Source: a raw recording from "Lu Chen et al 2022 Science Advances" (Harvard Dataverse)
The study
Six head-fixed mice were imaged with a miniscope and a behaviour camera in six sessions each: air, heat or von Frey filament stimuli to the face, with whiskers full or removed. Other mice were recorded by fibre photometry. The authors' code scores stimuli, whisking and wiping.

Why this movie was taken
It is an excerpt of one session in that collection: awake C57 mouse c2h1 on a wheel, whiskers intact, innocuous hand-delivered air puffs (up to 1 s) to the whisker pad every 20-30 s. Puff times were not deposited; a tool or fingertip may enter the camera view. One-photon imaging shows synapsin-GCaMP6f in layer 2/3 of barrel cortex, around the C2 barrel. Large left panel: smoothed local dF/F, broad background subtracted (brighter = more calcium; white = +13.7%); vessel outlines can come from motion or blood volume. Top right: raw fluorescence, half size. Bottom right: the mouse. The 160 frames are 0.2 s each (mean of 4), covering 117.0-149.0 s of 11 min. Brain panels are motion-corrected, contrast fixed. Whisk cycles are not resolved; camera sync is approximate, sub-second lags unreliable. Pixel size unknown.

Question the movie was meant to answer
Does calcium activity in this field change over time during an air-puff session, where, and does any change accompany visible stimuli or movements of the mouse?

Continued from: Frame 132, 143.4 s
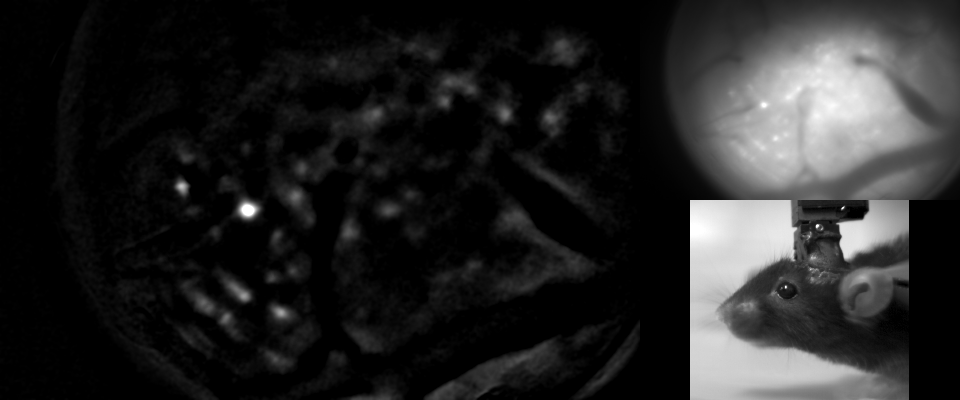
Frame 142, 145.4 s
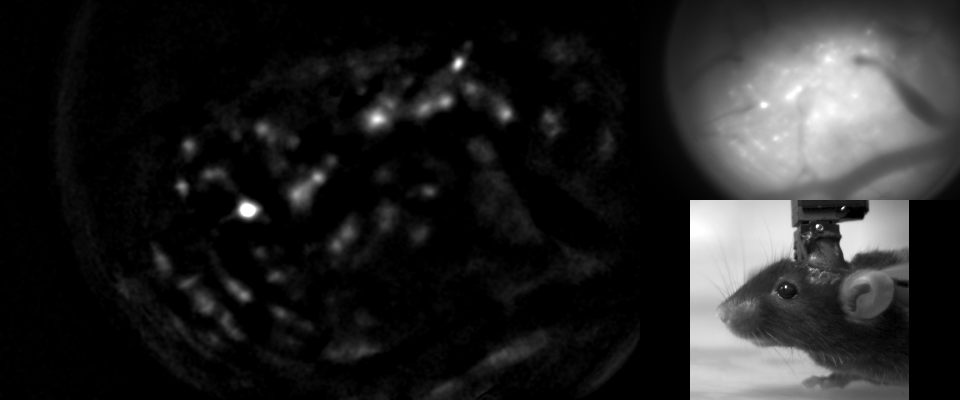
Layer 2/3 recruits the oblique band as the mouse's movement bout ends, while the dominant neuron keeps firing. That neuron stays at or above the top of the display range through 145.4 s, over two seconds, which suggests sustained spiking rather than one decaying transient, although its true peak cannot be read. Band cells, already faintly active, climb gradually from about 144.0-144.4 s, as does a group beside the central vessel. A cell at the band's upper end switches on later, by 144.8 s, and is much brighter by 145.4 s, when a few outer-side cells also emerge. The outer-side cell that dominated earlier dims.

The snout stays smeared until a forepaw reappears by 144.8 s, and the whiskers are sharp by 145.4 s. Recruitment late in a bout or just after it has now followed all five bouts seen, strengthening the link to movement or arousal, though the first rises precede the visible stop, and a delayed effect of the probable puff remains possible. The central vessel's dark outline fades by 145.4 s, so blood volume or focus may sharpen the final pattern, but the main band cells were already rising.

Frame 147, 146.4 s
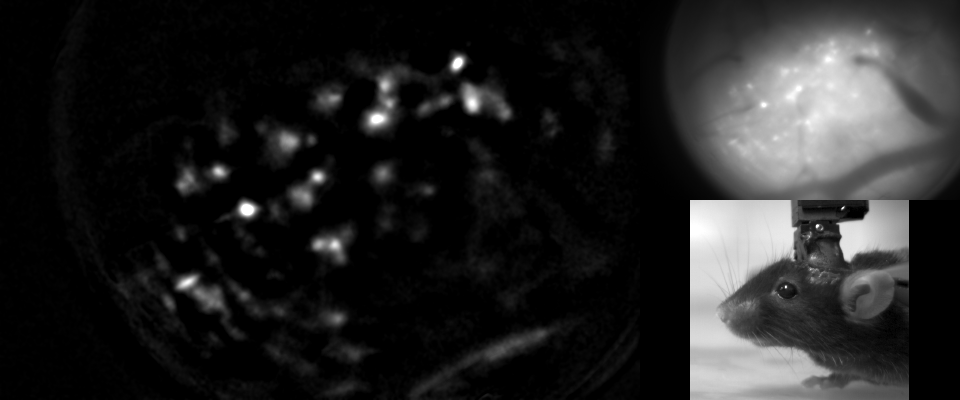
Layer 2/3 recruitment continues and strengthens after the mouse has stopped, so the population peak again follows the movement rather than accompanying it. The upper-band cell that switched on last keeps gaining calcium, and its neighbour rises steadily from 145.6 s to become one of the brightest cells. From about 145.8 s, cells flanking the mid-band, a close pair between the band and lower cluster, and one lower-cluster cell also climb. Many hold through 146.4 s, and more spots stand out in raw fluorescence, suggesting continued spiking across a distributed group. The dominant neuron remains close to the top of the display range, so any small decline is hidden, while a band pair and weak central cells fade.

The paw stays planted, the whiskers sharp and the eye open, with no tool visible. Lingering arousal or recurrent activity after movement probably sustains this firing, as after the 132–134 s bout, though spontaneous synchrony remains possible. Brain settling or refocusing may sharpen some spots, but the band pair fading between strengthening neighbours argues against focus alone.

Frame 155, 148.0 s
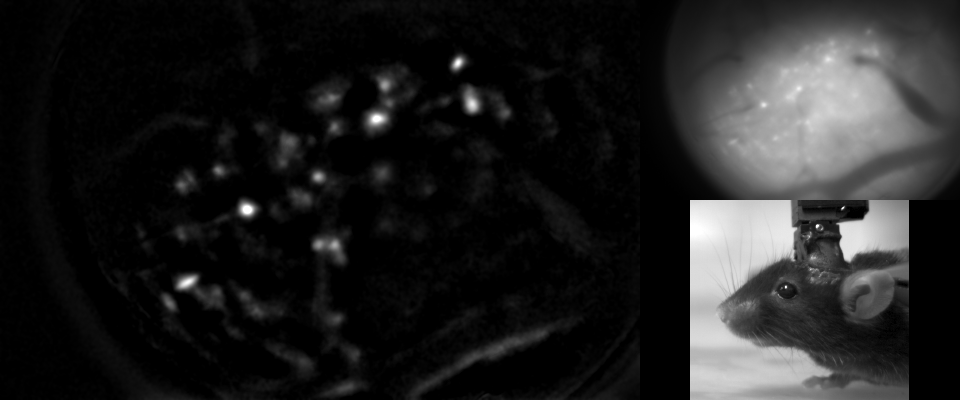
Layer 2/3 activity subsides gradually as the mouse stays still, leaving a few neurons to carry most of the signal. From about 146.6-147.0 s, the cells between the band and the lower cluster, the central cells and the diffuse band-flank patches all lose calcium. The bright mid-band cell, the long-dominant neuron and the upper-band cells dim only modestly. Because the decline is slow, firing is probably tapering as post-movement drive wanes, with continued spiking in the persistent cells. One small cell beside the bright mid-band cell runs counter to this, appearing from about 147.0 s and holding through 148.0 s, so some turnover continues.

The paw remains planted, the eye open and the whiskers visible, with no tool, so no overt event explains the fading. Raw fluorescence also dims broadly by 148.0 s, consistent with falling neuropil calcium, though blood absorption or focus could contribute. The central vessel's outline turns positive, probably as its blood volume recovers after movement or because its surroundings dim.

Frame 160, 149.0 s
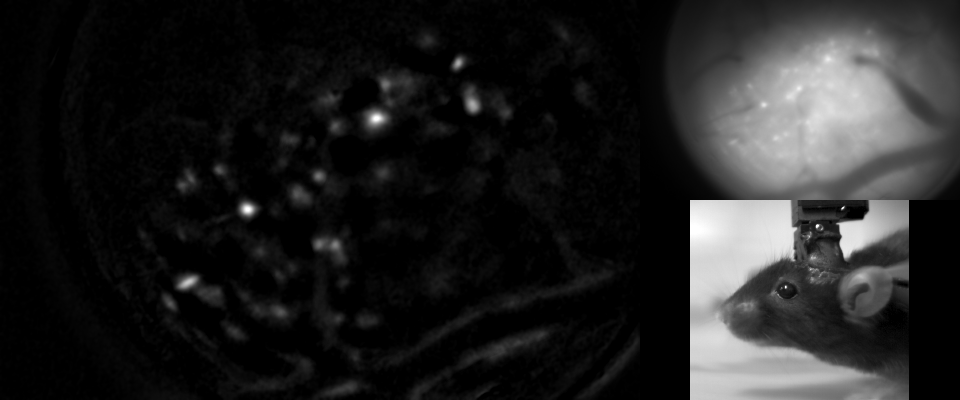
Layer 2/3 keeps quieting as the mouse begins another movement bout, so movement onset again brings no immediate strong recruitment of single cells. The two upper-band cells lose calcium and the diffuse patches flanking the band fade further, continuing a decline that began in stillness. The bright mid-band cell dims by under a tenth through 149.0 s and the long-dominant neuron by about a sixth, slowly enough to suggest that both are still spiking. Only faint spots appear, beyond the upper band and near the lower cluster.

The whiskers blur by 148.2 s, the forepaw lifts by 148.4 s and leaves view by 148.6 s, and the back then rises, consistent with whisking and stepping. No tool is visible, so the bout is probably self-initiated. Raw fluorescence reverses its fall and brightens by about 6% across the field within a second, as at earlier onsets; this fits a shared neuropil rise that the local signal subtracts, though motion or blood volume could cause it. Earlier bouts recruited distinct cells more than a second after onset; this one is too short to test that before the excerpt ends. The large vessel's outline splits by 148.8 s, so brain motion or refocusing may account for the faint spots and some of the dimming.

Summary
Whisker follicle afferents drive trigeminal, brainstem and thalamic neurons, which excite barrel cortex. Layer 2/3 neurons combine this input with movement and arousal signals, and GCaMP6f reports their recent spiking. Here a sparse, changing minority of cells carried the local activity.

The mouse made five complete movement bouts, at about 117.8-120.5, 123.2-124.6, 131.6-133.7, 136.7-138.2 and 140.5-144.8 s. Local activity was low or falling early in most of them, and a new set of cells rose late in each bout or just after it (120.4-121, 125-126, 133.5-135, 138-139 and 144-146.4 s). One further wave, at 122-123 s, came in a still mouse after the first tool approach. A tool reached the face twice, each time with a blink and an ear turn (121.0-121.2 and 141.1-141.3 s). Mid-band cells rose around the first approach; the second brought mostly quieting, although one neuron rose from 142.4 s and stayed bright. Activity then subsided, through a sixth movement onset at 148.2 s.

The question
The movie answers partly. Calcium clearly changes over time, in scattered cells along the oblique band, the lower cluster and the outer side (compare 117.0, 125.1, 134.1 and 149.0 s). Field-wide change cannot be judged from the local signal, which removes it; raw fluorescence brightened by roughly 3-12% at movement onsets and tool approaches, and neuropil calcium, focus and blood volume are not separated.

The link to stimuli is weak. Both tool approaches probably delivered a stimulus, judging from the blinks, but air was never visible. The first coincided with mid-band recruitment, which began at 120.4 s as the mouse was stopping and before the blink; the second fell during running. The link to movement is more consistent but delayed: cell rises best followed body motion by about 1.2 s. Single-cell turnover also occurred in stillness (127-130 s), so neither cause is established. Puff times and many trials are needed.

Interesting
1. Recruitment came late in all five bouts or just after them (120.8, 125.5, 134.1, 138.5, 146.4 s). This could reflect slow arousal, movement-end signals or suppression during whisking. It contrasts with work in which many layer 2/3 neurons increase activity at running onset [PMC6565743], although an early broad rise may be hidden in the background. In this mouse's whisker-trimmed session, the band also brightened 1-2 s after the tool and body movement, so intact whiskers may not be required. Confidence is moderate for the timing, low for the cause. Test: align many bouts to wheel speed, high-speed whisker video and pupil size, then silence motor or neuromodulatory input.

2. The central vessel darkened relative to tissue with movement (132.7, 138.5, 141.8-144 s) and recovered afterwards. Its own raw brightness did not fall; the tissue brightened more. Brighter tissue around an absorbing vessel explains this simply, and dilation or focus may add to it. Test: two-photon vessel diameter imaging, or a calcium-independent reference wavelength.

3. The neuron that dominated at 120.0-120.8 s and the one that stayed bright from about 143 to 149 s lie at the same site. That site also brightened weakly near 124.5, 133.5 and 137.6 s, once in each bout without a tool, and stayed dark through the long rest before 132 s. It may be a movement-linked cell, with its largest responses in the two bouts near tool approaches; because its first rise preceded the tool, the puff is not needed to start it. The shared site is well supported, but overlapping cells and only five bouts limit the claim. Test: two-photon-targeted recording across repeated puffs and bouts, with cell typing.

